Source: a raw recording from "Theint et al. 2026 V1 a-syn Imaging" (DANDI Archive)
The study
The authors inject primary visual cortex (V1) of Thy1-jRGECO1a mice with alpha-synuclein pre-formed fibrils, which seed aggregates, or a control solution, and image the awake mice through a cranial window over the following months. They ask how this pathology affects spontaneous and visually evoked activity.

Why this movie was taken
It is one of many recordings, here with gratings 1 month after injection; nobody chose it for what it shows. The file does not say which injection this mouse got. Two-photon imaging in upper-layer V1, head-fixed. jRGECO1a brightens when neurons and their processes fire; it does not report aggregates. Left: fluorescence, fixed contrast. Right: same field, dF/F from 0% (black) to +67% (white) against each pixel's 30th percentile in this clip, so constant brightness is not shown; faint flickering grain is photon noise. Gratings in one of 8 directions lasted 1 s, with 3 s of gray between; onsets and directions are not in the file. 150 frames, 0.4 s apart (four 10 Hz frames averaged), 0 to 59.6 s, an excerpt. Pixels 1.1 µm. Sideways motion was aligned; motion in depth and bleaching were not corrected.

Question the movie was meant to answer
Which cells or processes, if any, change brightness during grating viewing, when, and how strongly?

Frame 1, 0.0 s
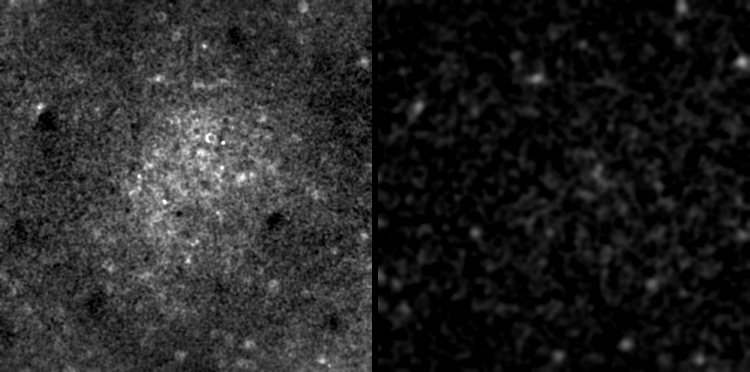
The tissue is upper-layer V1 of an awake mouse, where excitatory neurons expressing jRGECO1a sit in a dense felt of dendrites and axons. Spikes open voltage-gated calcium channels, calcium binds the sensor, and it brightens within tens of milliseconds and dims over several hundred, so a 0.4 s frame shows bursts of firing rather than single spikes. In mouse V1 generally, each grating direction drives only a sparse, scattered subset of cells, and locomotion and arousal change the size of those responses. The wider study asks whether seeded alpha-synuclein disturbs this activity; here the injection is unknown and aggregates are invisible.

Baseline fluorescence shows diffuse neuropil with a few soma-sized rings, consistent with sensor kept out of the nucleus, and compact bright dots that may be processes or sensor stored in lysosomes, as reported for jRGECO1a elsewhere. Dark gaps are probably blood vessels. The brighter centre may reflect uneven optics or depth as much as expression.

The network looks mostly quiet now. Only a handful of scattered small spots, some soma-sized, are modestly above their own baseline, while the neuropil stays near the noise. Whether they are answering a grating or firing spontaneously cannot be told from one frame.

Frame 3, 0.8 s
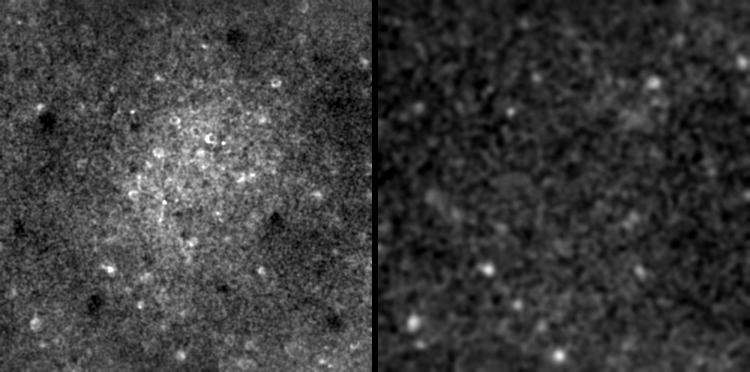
A small, changing set of neurons is now firing, while the surrounding neuropil rises weakly. By 0.4 s, a cell near one edge of the field and a compact spot beside a presumed vessel have brightened sharply. By 0.8 s the vessel-side spot is nearly back down while the edge cell remains raised, and other scattered cells have come on, including two well-separated ones that were at baseline 0.4 s earlier. This staggered turnover fits brief bursts in different neurons, with calcium entering quickly and being pumped out over several hundred milliseconds, rather than one synchronous population event.

The faint rise across the neuropil appears by 0.4 s and persists, so it probably reflects summed input to many fine dendrites and axons, from a grating or a change in arousal. A slight depth shift is a real alternative, since several soma rings also look crisper at 0.8 s. Without stimulus times, a grating response remains unproven.

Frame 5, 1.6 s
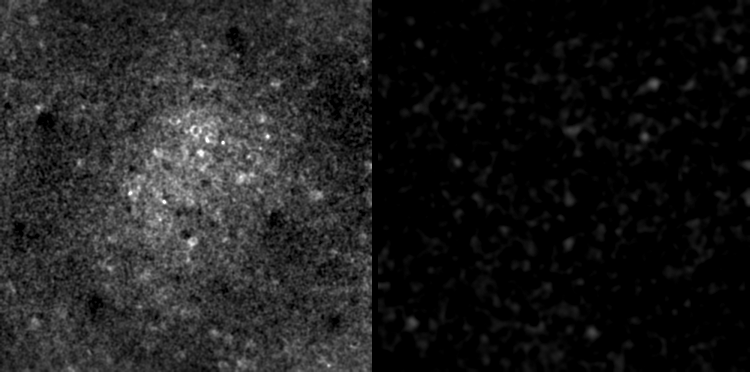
Firing keeps passing between neurons until 1.2 s, after which almost the whole field dims at once, as the network's input and firing drop away. At 1.2 s several cells near the centre brighten from near baseline, while a cell that was strong at 0.8 s is already fading and the lower-edge cell and another near the upper edge stay raised. That staggered turnover, with neuropil signal also subsiding, fits separate bursts followed by calcium clearance.

By 1.6 s nearly every active cell is faint, including those that had just come on, and most neuropil is at or below its own baseline. A fall this quick does not require the tissue to move: in Thy1-jRGECO1a mice the sensor's signal halves in about 0.11 to 0.18 s after the last response peak (PMC6181368), well inside one frame. Some soma rings do blur while others and a few dark gaps sharpen, so a small depth shift probably adds to the dimming. The two cannot be fully separated here, so the earlier neuropil rise remains a possible response rather than an established one.

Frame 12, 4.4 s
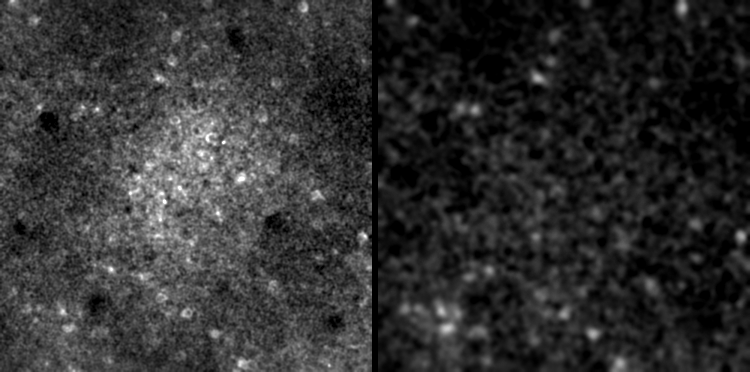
Firing has resumed in scattered neurons, building after a near-silent stretch at 2.0 to 2.4 s. One cell near a lower vessel flares alone at 3.2 s and is down by 3.6 s, when a neighbour starts to rise. By 4.0 s several well-separated cells are on. By 4.4 s more have joined, including a tight group beside that vessel, while some of the 4.0 s cells have already faded. Cells near the upper edge and beside another vessel persist across both frames, as expected when calcium clears over several hundred milliseconds.

This recruitment comes about 4 s after the first bout, matching the grating cycle, so a stimulus response is plausible, though two bouts cannot establish it.

Neuropil also rises, most clearly at 4.4 s, probably reflecting summed input to dendrites and axons. However, many soma rings sharpen then too, so returning focus may inflate both this rise and the count of newly active cells.

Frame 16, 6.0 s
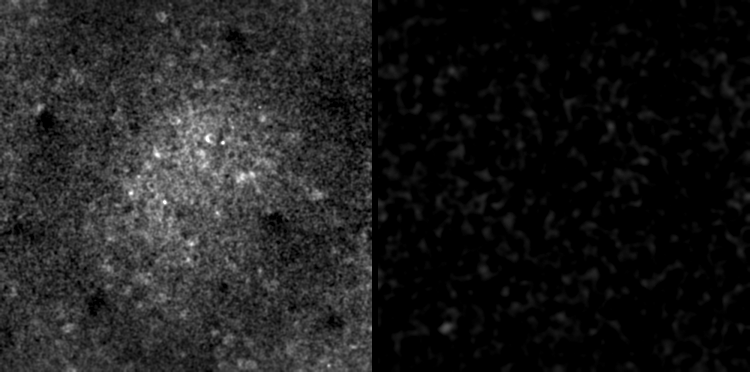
Scattered neurons reach the peak of this bout by 4.8 to 5.2 s, then activity falls back almost everywhere. The strongest is a cell beside the lower vessel: it climbs to the top of the scale (at least +67%), holds for both frames, is at about +44% at 5.6 s and only a trace at 6.0 s. That fits sustained firing followed by calcium clearance. A neighbour and several cells toward the upper edge rise less, some peaking at different times.

Neuropil stays raised from 4.4 to 5.2 s, then drops field-wide within 0.4 s. The earlier rise lasted from 0.4 to 1.2 s and also ended abruptly, exactly 4 s before. Two rises about 1 s long, one grating cycle apart, fit stimulus-driven input. Leaking screen light is a poor explanation for the change, because it would add equally everywhere, whereas the dark vessel lumens change far less than the labelled tissue around them. Movement locked to the stimulus remains possible. Some rings remain crisp at 5.6 s, so defocus alone explains that fall poorly, but many blur by 6.0 s, when the remaining quiet is less trustworthy.

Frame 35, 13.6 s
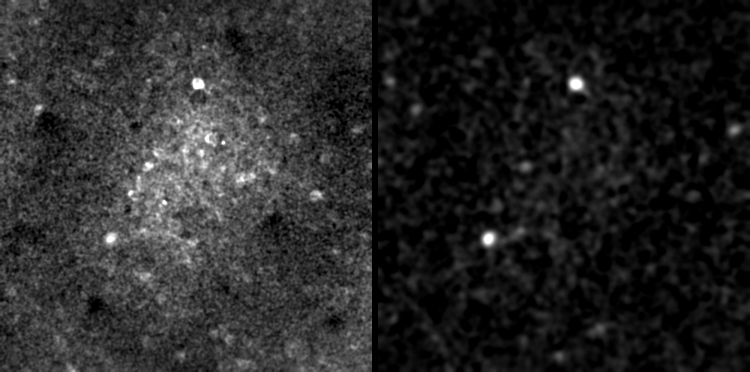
Firing passes between small sets of neurons, and at 13.6 s two widely separated cells dominate, both reaching the top of the scale (at least +67%). The cell above the centre had already fired at 11.6 to 12.4 s and was near baseline by 13.2 s, so this is its second burst. The one at lower left was quiet until it recruited within 0.4 s. A faint thin process running inward beside the lower cell may be its own dendrite or axon, or a neighbouring fibre. Elsewhere, a cell at the upper edge fires at 6.8 s and again, at the top of the scale, at 11.6 s. A lower-edge cell peaks at 8.4 s and is quiet by 9.6 s, and an upper-left cell is bright at 12.0 to 12.4 s and gone by 13.6 s.

Neuropil is raised from 7.2 to 8.4 s, sinks to its low at 10.4 to 10.8 s, then jumps within 0.4 s and stays raised until 13.2 s. The deep lows at 2.0, 6.0 and 10.8 s lie 4 to 4.8 s apart, so the grating cycle is still in view, although the rises differ in length and size. Several rings are crisp at 13.6 s, so defocus does not explain the two bursts.

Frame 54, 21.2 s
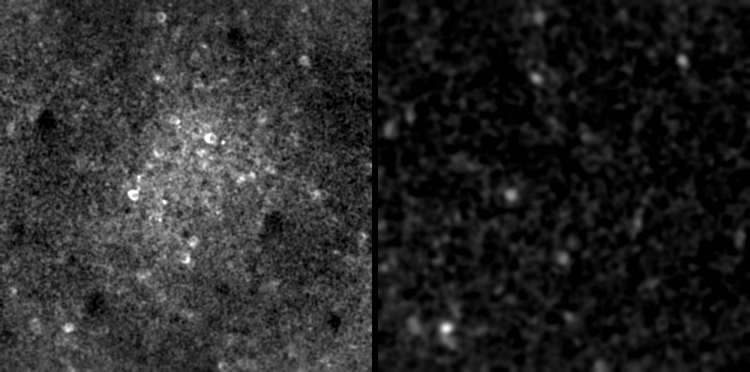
The two strong bursts of 13.6 s end at once, both cells being near baseline by 14.4 s, and other neurons take over. The spot beside the upper-left vessel reaches the top of the scale (at least +67%) at 14.0 to 14.4 s, returns at 15.6 s and again at 19.6 to 20.0 s, and is gone by 21.2 s. A lower-edge cell is strong at 14.0 s and again at 16.8 to 17.2 s. At 19.2 to 19.6 s an upper-left and an upper-right cell each reach the top of the scale. Another upper-right cell is raised from 14.4 to 16.0 s, quiet from 16.8 s, and raised again by 20.8 s.

The lower-left cell beside the vessel nears the top of the scale at 20.8 to 21.2 s, 16 s after its burst at 4.8 to 5.2 s. That is four grating cycles. If the eight directions were shown in a fixed order of equal steps, four cycles would bring the opposite direction of the same orientation, so this cell may be orientation-tuned; the order is not known.

Neuropil is raised at 16.8 to 17.2 s and again at 20.8 s, 4 s later, with its lowest point between, at 18.4 s. No deep low came near 14.4 s, so the rhythm can miss a cycle. The bright ring near the centre scarcely changes, suggesting high resting sensor signal.

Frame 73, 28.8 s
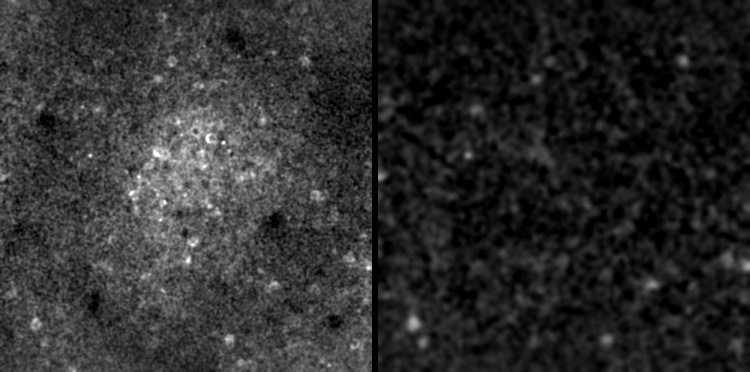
Activity across the network swings between near silence and brief recruitment of changing cells. The recurring spot beside the upper-left vessel reaches the top of the scale (at least +67%) at 22.0 s and is fading by 22.4 s. By 23.6 s neuropil is raised field-wide and four separated cells are bright, the upper-right one at the top of the scale. At 26.8 s neuropil jumps again within 0.4 s and a new set fires, led by a cell right of centre at the top of the scale, one left of centre close behind. As these fade, a lower-right cell that was near baseline reaches the top of the scale at 27.6 s and is back down by 28.4 s, consistent with a short burst and calcium clearance. The lower-edge cell fires repeatedly, at 23.6, 24.4, 26.8 and 28.0 to 28.4 s. At 28.8 s modest activity lies in other cells, including a neighbour of the lower-left cell active at 21.2 s.

Field-wide lows come at 22.4 to 22.8 s and again between 25.2 and 26.4 s. With the low at 18.4 s they keep close to the 4 s grating cycle, as expected if much of the shared input is stimulus-driven. Several rings stay crisp at 26.4 s, so defocus alone explains that low poorly.

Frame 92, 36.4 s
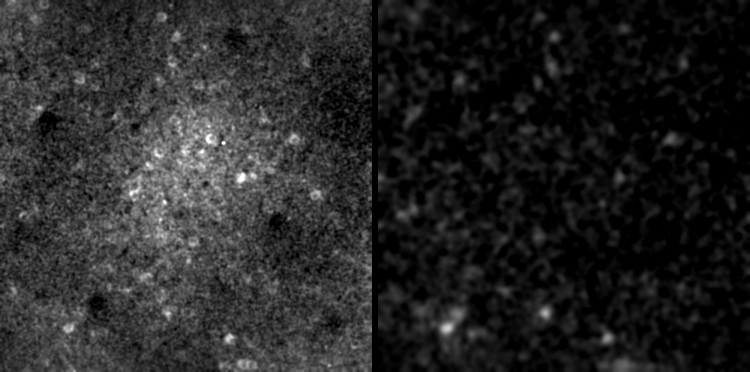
The network keeps alternating between near silence and sparse recruitment, with different cells taking part. After a field-wide low at 30.4 to 30.8 s, a left-edge cell comes on first at 31.2 s and stays up until 32.4 s. At 31.6 s an upper-left cell and the lower-edge cell reach the top of the scale (at least +67%), and most of this wave has faded by 32.8 s. The recurring spot beside the upper-left vessel is at baseline at 32.8 s, reaches the top of the scale at 34.0 s and is nearly gone by 34.8 s, consistent with a burst followed by calcium clearance. At 36.4 s firing is mainly in lower cells. The one beside the lower-left vessel is climbing through about +54%, roughly 16 s after its last burst, which itself came 16 s after its first.

Neuropil is raised from 31.6 to 32.8 s, then peaks for a single frame at 34.0 s and collapses by 34.4 s. The lows at 30.4 and 34.4 s are exactly one grating cycle apart, so the shared rhythm holds even though the rises between them vary, as they may with direction or arousal. Different somata sharpen at 34.0 and 36.4 s, so depth motion may contribute to these changes.

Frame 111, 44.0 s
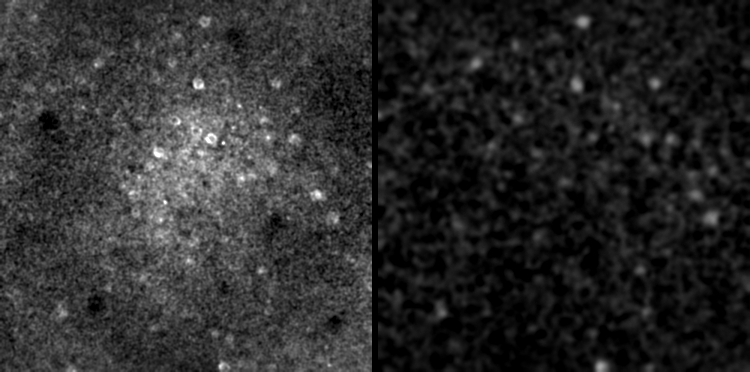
Recruitment comes in three bouts separated by near silence. The lower-left cell beside the vessel, rising at 36.4 s, reaches the top of the scale (at least +67%) at 36.8 to 37.2 s, again 16 s after its previous peak, then declines as the whole field falls to a low at 38.4 s. At 38.8 s, with neuropil still almost dark, a cell left of centre jumps to about +50%. It reaches the top of the scale at 39.2 s, just as neuropil rises and others join, and is near baseline by 40.0 s. Its burst therefore led the field-wide rise by about one frame rather than being independent of it. A cell near the lower edge, active at 36.4 s, reaches the top of the scale at 40.0 s.

Neuropil is raised from 39.2 to 40.8 s, low from 41.2 to 42.4 s, and raised again from 43.6 s. The third bout peaks early, at 43.2 s, when a cell above centre and one at the lower edge reach the top of the scale. By 44.0 s it is moderate and mostly in upper and right-hand cells. A cell at the upper edge fires in both of these later waves; most other partners change.

The lows at 38.4 and 42.4 s are exactly one grating cycle apart, and changing membership would fit gratings of different directions. Sharper rings at 40.0 and 44.0 s mean depth motion may exaggerate the waves.

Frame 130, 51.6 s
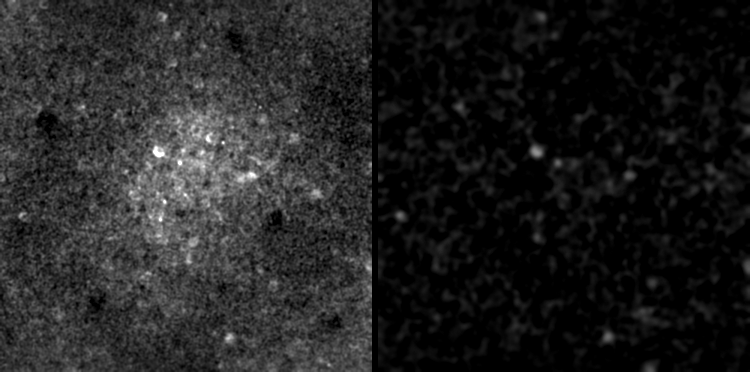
The network fires in several strong multi-cell bursts before it quiets. At 45.6 s, after a low at 45.2 s, a neighbouring pair above the centre and a cell left of centre flare, the brightest reaching the top of the scale (at least +67%). The persistently bright ring near the centre rises with them by about 65%, so that neuron can fire. At 46.8 to 47.2 s a different pair dominates, the cell just above centre beside that ring and one right of centre, both at the top of the scale. At 48.0 s a lower-right cell jumps to about +53% while neuropil is low. Several compact spots light up at lower left at 49.2 s; they may be separate cells or parts of a shared process. The cell above the centre that fired at 45.6 s flares again at 50.0 s and fades by 50.4 s, when only a left-edge cell and one below and left of centre stand out. By 51.6 s a cell left of centre is modestly raised.

Neuropil rises briefly at 45.6 and 47.2 s and stays high from 48.8 to 50.0 s, then collapses within 0.4 s. The 45.6 and 47.2 s rises are closer than one grating cycle, so some of this activity is not simply paced by the stimulus. The tissue pattern changes sharply from 45.2 to 45.6 s, and the upper field is darker at 45.2 s and the lower at 46.4 s, suggesting tilt or depth motion contributes.

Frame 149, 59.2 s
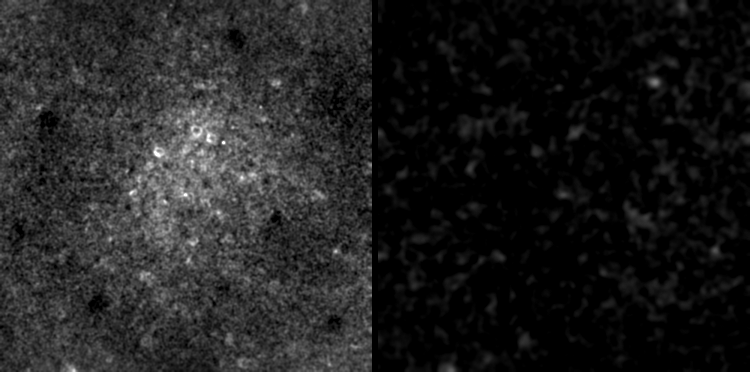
The network goes through its strongest multi-cell bout, then falls nearly silent. At 52.8 s neuropil rises field-wide and the lower-left cell beside the vessel reaches the top of the scale (at least +67%), 16 s after its peak at 36.8 s. Peaks near 4.8, 20.8, 36.8 and 52.8 s recur every four grating cycles, as expected of an orientation-tuned neuron if the eight directions follow a fixed order of equal steps.

By 54.0 s neuropil is low, but several well-separated cells are bright, the strongest just above centre. That cell stays bright at 55.2 s while most partners fade and a right-edge cell peaks. This bout falls where neuropil is usually near its low, so it may be spontaneous or tied to arousal rather than to a grating. The central cell's ring is crisp yet near baseline at 59.2 s, so refocusing alone cannot explain its burst.

At 56.4 to 56.8 s neuropil rises again, about 4 s after the last rise. A neighbour of the lower-left cell flares first, then that cell itself returns more weakly, and a lower-edge cell is strong. The central ring is missing at 52.8 and 56.8 s, so a recurring depth shift accompanies these rises. An upper cell fires almost alone at 58.0 s and is gone by 59.2 s, as the whole field sinks to a low at 58.4 to 58.8 s.

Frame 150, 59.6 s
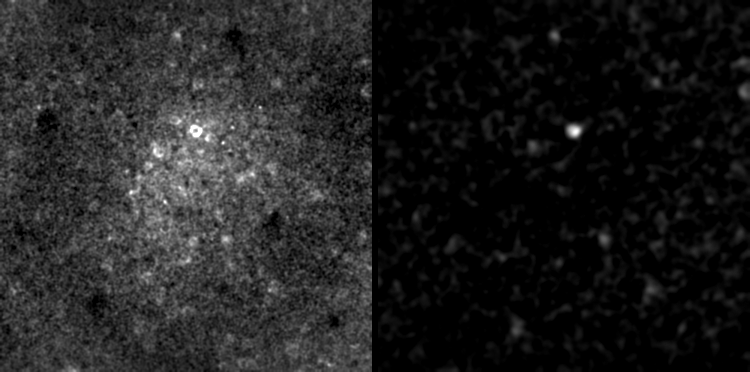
A single neuron just above the centre starts a strong burst while the network around it stays nearly silent. Its soma was only modestly above baseline at 59.2 s (about +18%) and reaches the top of the scale (about +67%) at 59.6 s, as expected if rapid spiking opens calcium channels faster than calcium is cleared. The cytoplasmic ring brightens around a still-dark nucleus. It lies in the same place as the cell that fired at 46.8 to 48.0 s and led the 54.0 s bout, so it can fire again within seconds. It is not the persistently bright ring, which lies right beside it and shows no rise now.

A few scattered cells, including ones near the upper and right edges, rise modestly, while the upper-right cell fades. Neuropil stays low, so this burst needs no field-wide rise so far. The neighbouring bright ring becomes less distinct but remains in place, so a small depth shift is likely and may affect the weaker changes. It hardly explains this burst, because the cell's own ring was already in view 0.4 s earlier without being nearly so bright. The clip ends before its decay, and a grating response cannot be separated from spontaneous firing.

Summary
In upper-layer V1, spikes open calcium channels and jRGECO1a brightens. The signal fades as calcium is cleared, so these 0.4 s frames show bursts, not single spikes. Activity here was sparse, with changing membership. Waves of scattered cells came around 0.4–1.2 s and 4.4–5.2 s, then among others near 11.6, 13.6, 23.6, 26.8, 31.6, 36.8, 39.2, 43.2, 45.6, 46.8–47.2, 52.8 and 54.0–55.2 s (the strongest), with near silence between. Most bursts faded within one or two seconds, and many cells returned. Neuropil rose and fell with a period of 4 s, the grating cycle, highest about 0.8 s and lowest about 2.4 s into each 4 s counted from the clip's start, a swing of about 8%. Single cycles vary or drop out, and the imaged plane shifts a little on the same cycle.

The neuron flaring at 59.6 s lies beside the persistently bright ring and is in the same place as the cell that led the 54.0 s bout.

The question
Largely answered at the level of the population, less so for each cell. Scattered somata, compact spots and a weaker, diffuse neuropil changed. Many cells reached at least +67%, where the display saturates, and others rose moderately. The 4 s rhythm is far stronger than chance. It also appears in three other grating recordings from the study, one from this mouse, but in neither of two dark-screen recordings, so part of this activity is stimulus-linked. The rhythm cannot all be credited to firing, because focus moves with it. Leaking screen light fits poorly, as brightness changes scale with the tissue's own fluorescence. Which cell answered which grating stays open, since onsets and directions are missing. Nothing here addresses alpha-synuclein effects.

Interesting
First, the set of active cells recurs best after 32 s, and also after 16 s, whereas tissue outside these cells recurs every 4 s without preferring 32 s. Eight directions at 4 s each in a fixed order of equal steps would repeat after 32 s and return to the same orientation after 16 s, so direction and orientation tuning is the likely cause. The cell beside the lower-left vessel peaks near 4.8, 20.8, 36.8 and 52.8 s. The same 32 s recurrence is found in the three other grating recordings and is absent in the two dark-screen ones. I am confident of the recurrence, less so of the order; the stimulus log would settle it.

Second, some strong bursts come when neuropil is low (48.0, 54.0 and 59.6 s). They could be spontaneous, arousal-related or sharply selective. Running and pupil records with repeated trials would separate these. The 38.8 s burst differs: it only preceded a field-wide rise by about one frame.

Third, one ring near the centre stays bright with little dF/F change most of the time, yet rises about 65% at 45.6 s with its neighbours. It is therefore probably a live, responsive neuron with high resting sensor signal, although the focus was changing then. Its dark nucleus also argues against an unhealthy, nucleus-filled cell. Depth-corrected imaging and post hoc staining, including for aggregates, would help.

